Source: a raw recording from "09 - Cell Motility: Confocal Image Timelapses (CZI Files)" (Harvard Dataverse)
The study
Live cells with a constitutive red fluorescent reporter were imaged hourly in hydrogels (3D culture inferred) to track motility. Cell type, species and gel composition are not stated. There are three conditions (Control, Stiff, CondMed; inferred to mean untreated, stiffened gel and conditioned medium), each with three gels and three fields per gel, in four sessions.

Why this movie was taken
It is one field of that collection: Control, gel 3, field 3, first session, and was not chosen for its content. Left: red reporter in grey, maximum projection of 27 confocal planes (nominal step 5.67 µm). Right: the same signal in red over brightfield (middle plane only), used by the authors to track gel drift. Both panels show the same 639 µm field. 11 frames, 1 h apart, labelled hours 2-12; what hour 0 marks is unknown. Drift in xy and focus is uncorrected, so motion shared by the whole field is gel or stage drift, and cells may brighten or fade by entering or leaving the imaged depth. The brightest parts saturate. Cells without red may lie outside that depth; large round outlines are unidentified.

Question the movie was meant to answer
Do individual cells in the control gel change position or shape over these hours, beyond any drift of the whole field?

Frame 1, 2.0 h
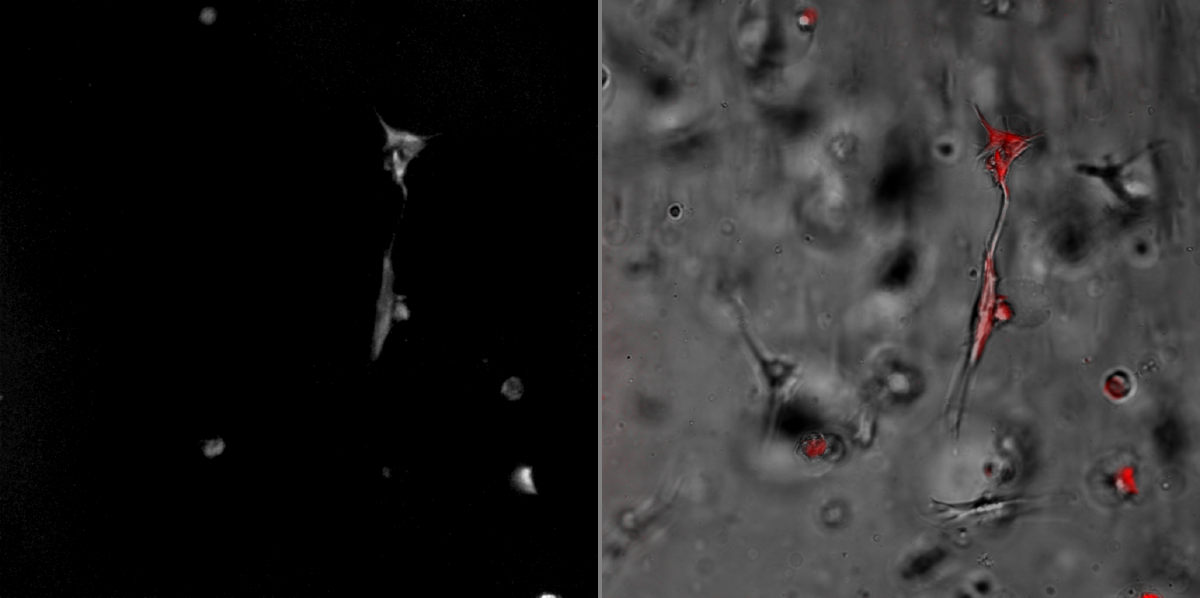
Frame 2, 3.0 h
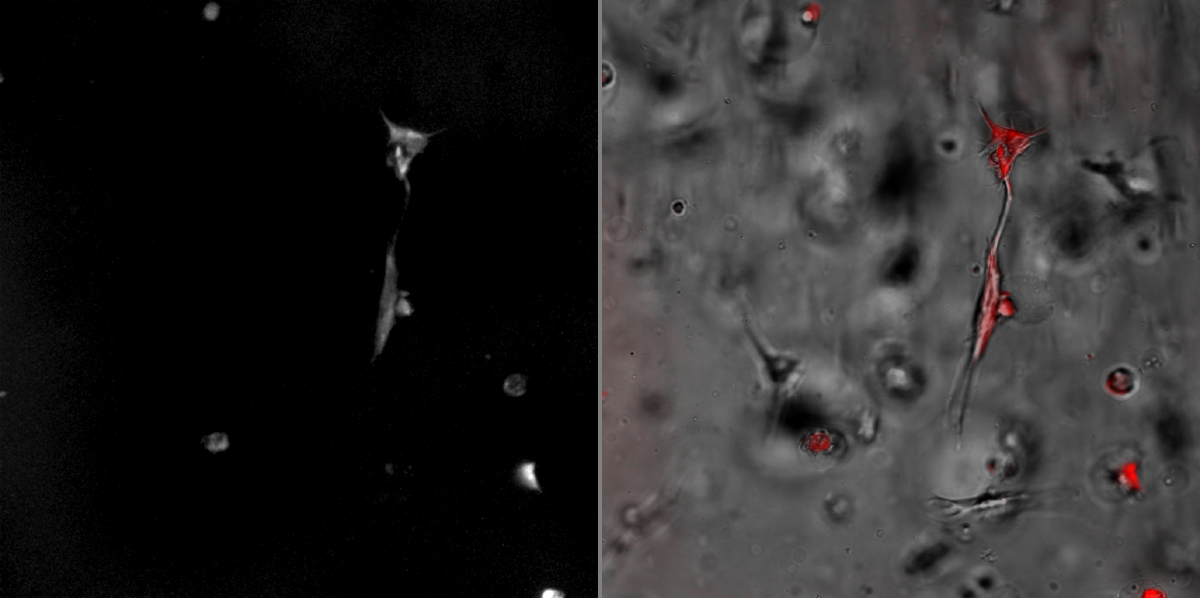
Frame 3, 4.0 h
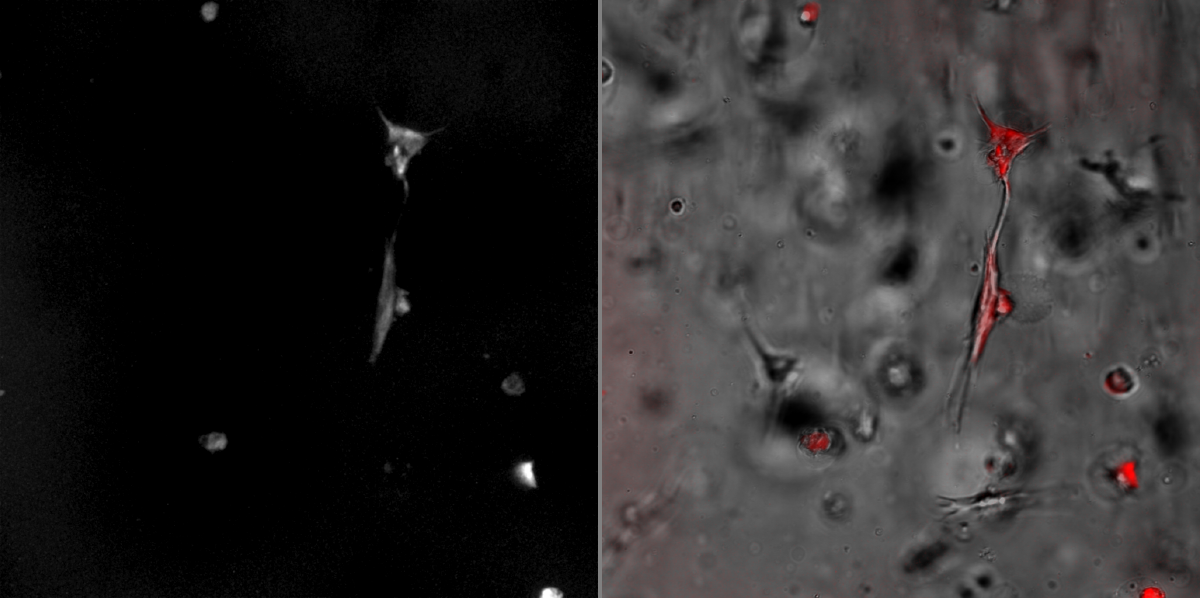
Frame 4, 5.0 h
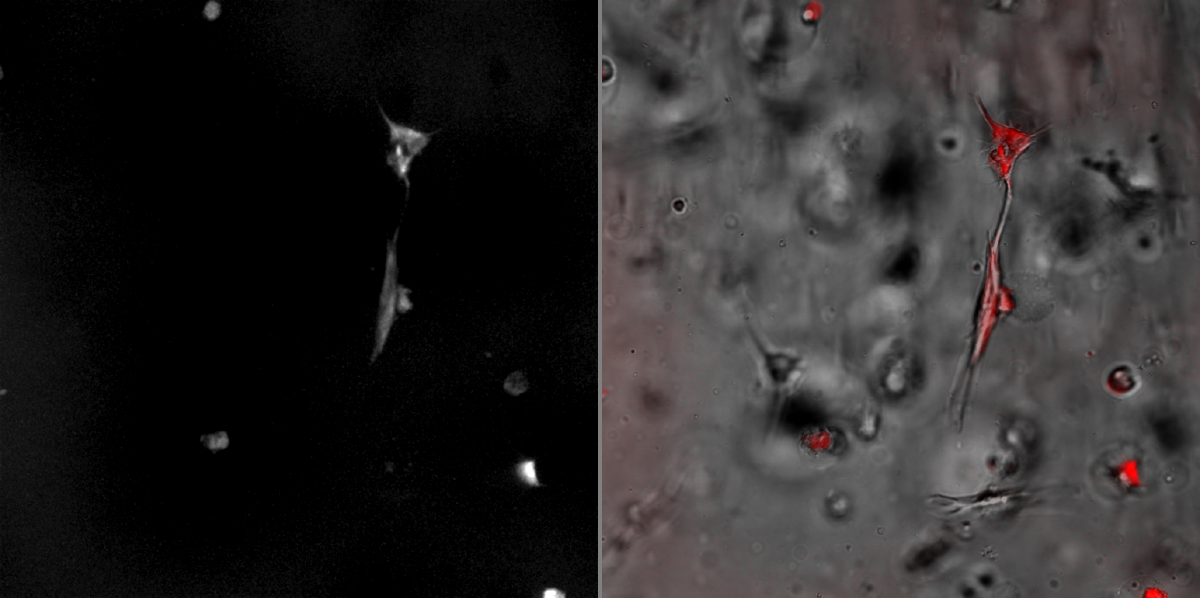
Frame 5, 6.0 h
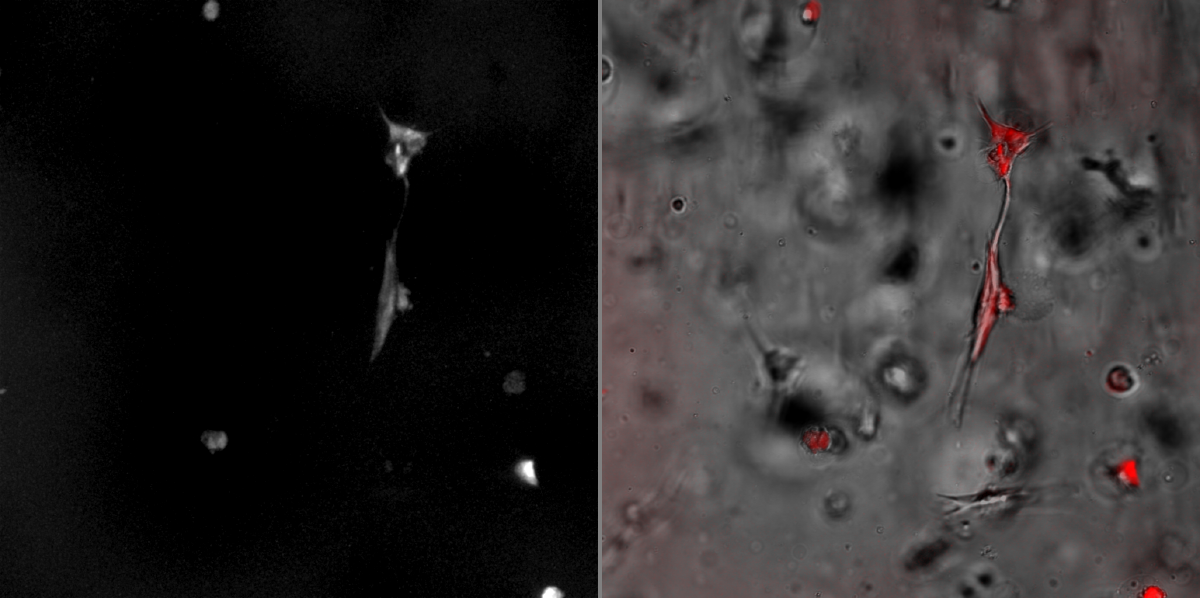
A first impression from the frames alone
Unlabelled cell loses one process and later bears a long one along the same path without moving its body. Seen: the thin process running up and away is lost between 2 and 4 h, leaving its far end as a dark spot. The left arm shortens from 6 h, a stub withdraws by 11 h, and by 12 h a dark process of about 45 µm lies along the earlier path, mostly gained in the last hour. The body stays in place. Established: cells in gels can leave tracks or retraction fibres that later protrusions reuse. Inference: the cell may refill a persistent thread or gel channel, or switch its polarity from the left arm to the upper right. The apparent gain of 25-30 µm in an hour may instead be tilt into the single brightfield plane.

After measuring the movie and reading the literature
Cell arm vanishes, then regrows toward same spot
In 2 of 8 gel-held cells followed hour by hour, an arm disappeared and an arm later reappeared along the same or nearly the same line; in one of them a faint empty outline was left and refilled, but whether old routes steer new arms is untested.

Cells in soft gels probe their surroundings with long arms. Does an arm that has gone steer the next one? That cause is untested here: there are no other brightfield planes, no matrix label, and too few events for a chance level. What can be shown is the sequence of shapes.

In the main movie, after drift removal, the first reader's sequence is real. At 2 h a thin arm joins the cell to a dark node about 37 µm away. It breaks mid-way at 3 h and by 5 h only the node is left, darker than before. The left arm, steady until 6 h, loses 11-13 µm by 9-12 h. At 11 h a taper leaves the body close to the old line, and at 12 h a thicker arm reaches the node, about 30 µm gained in an hour. The body moves no more than about 1 µm. The new arm bows up to 4.8 µm from the old course, so endpoints are shared and the path is only nearly the same. A third arm, to the right, is present at 3-5 h, missing at 6 h and back on its line at 7-8 h.

The excerpting of the data could have produced this: brightfield is one plane, and an arm tilting out and back would look alike. Neighbours show no focus jump at 12 h, though sharpness is then lowest, and this cell has no usable reporter.

One other cell helps. In a conditioned-medium gel a fork prong fades at 9-10 h, leaving a faint outline with a defined end, then refills to that end at 11 h and passes it at 12 h. Its reporter, projected through 27 planes, exceeds all 64 control bands at 8, 11 and 12 h and is inside their range at 9-10 h. Tilt out of one plane does not explain that. It is not flawless: at 2-4 h the reporter is also at background while the prong is present, from display cut-off, and 10 h may suffer likewise.

The count is 2 of 8 cells inspected in six movies, and 1 of 8 with an outline. Six showed nothing similar, and one of these grew a branch with no visible predecessor. The automatic screen failed its control, so there is no rate.

For the main cell I put guided reuse at about 50%, tilt at 30%, an independent arm at 17%. Channel and retained thread cannot be told apart.

The dataset record is silent and no paper was found. The nearest opened paper, PMC8257581, shows footprints drawing whole cells back on patterned surfaces; cycling protrusions with a still body are also known (PMC4623072). What remains is one arm re-entering a vacated outline in a gel: a new case of a known kind.

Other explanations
1. The process was there throughout, tilted out of the single brightfield plane and back: about 30%. For: the cell is partly out of focus, the node could be where an oblique process crosses the plane, the right-hand process blinks on and off, and sharpness is lowest at 12 h. Against: neighbouring areas do not change unusually at 12 h, the returning process is thicker and bowed differently, and the left arm and stub change in the same hours. Not excluded in the main cell.

2. Independent new protrusion that reached the same place by chance, or because the node is a fixed attachment: about 17%. For: mid-path offset; no chance level available; a branch in another cell grew where none was seen before. Against: the taper at 11 h starts on the old line.

3. A process of another, unseen cell: about 3%. Against: continuous with the taper at the body.

4. Drift, registration, splice or display artefact: under 1%.

Polarity switch from left arm to upper right: compatible with the main reading. The left arm shortens 4-5 h before the new process appears and the body does not move, so coupling is not shown.

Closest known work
Nearest: PMC8257581 (opened at keyword passages). Cells on 1D/2D micropatterns leave long-lived footprints that bias them back to visited areas. Same: reuse of a visited path. Differs: whole-cell movement of MDCK cells on patterned surfaces. Left as new: a single arm, in a gel, with a still body, and in one cell a visible vacated outline that refills.

- PMC4623072 (opened at passages): fibroblasts in collagen show 'contractile shaking', likely cycles of protrusion extension and retraction; in fibrin, protrusions extend and retract without the body moving. Same: cycling with a still body. Differs: reuse of a path not described in passages read.
- PMC8956187 (opened at passages): single cells align collagen and reinforce their own direction. Same: self-made guidance. Differs: fibre alignment and migration persistence.
- PMC3857815 (opened at passages): dermal fibroblasts in degradable PEG gels, multipolar, vinculin at protrusion tips. Differs: path reuse not described in passages read.
- PMC10980809 (opened at passages): microtracks guide migration in gels. Differs: engineered tracks, whole-cell migration.
- PMC7465517 (opened at passages): memory of pseudopod position. Differs: intracellular memory, mainly Dictyostelium.
- PMC3531413 (opened at passages): retraction and reinforcement after imposed stretch.
- PMC11473597 (search abstract only): bodies form at tips or junctions of retraction fibres; a possible identity of the fixed spots, untested.

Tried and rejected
- Screen of all six movies for dark lines that vanish and return: did not flag the known process in the main movie, so not used.
- Minimum-filter kymograph on the main path: contaminated by a fixed shadow and the dark edge near the node; replaced by ridge contrast.
- Reporter in the main cell: only haze, so it could not test tilt.
- Reporter in the CondMed prong at 2-4 h: at background although the prong is present; only later hours are interpretable, and 10 h less so than 9 h.
- Close look at Control gel 2 field 1, Stiff gel 2 field 3 and the main movie's reporter-positive structure: no loss and return; one new branch without a visible predecessor.
- Upper-left process in Control gel 3 field 1: changes length, no clean loss and return.
- Lower branch of the CondMed cell: changes shape under defocus with a moving neighbour; not counted.
- Ten literature searches: none returned a paper describing re-entry of one process into its own vacated channel. Title and abstract search is weak evidence of absence.

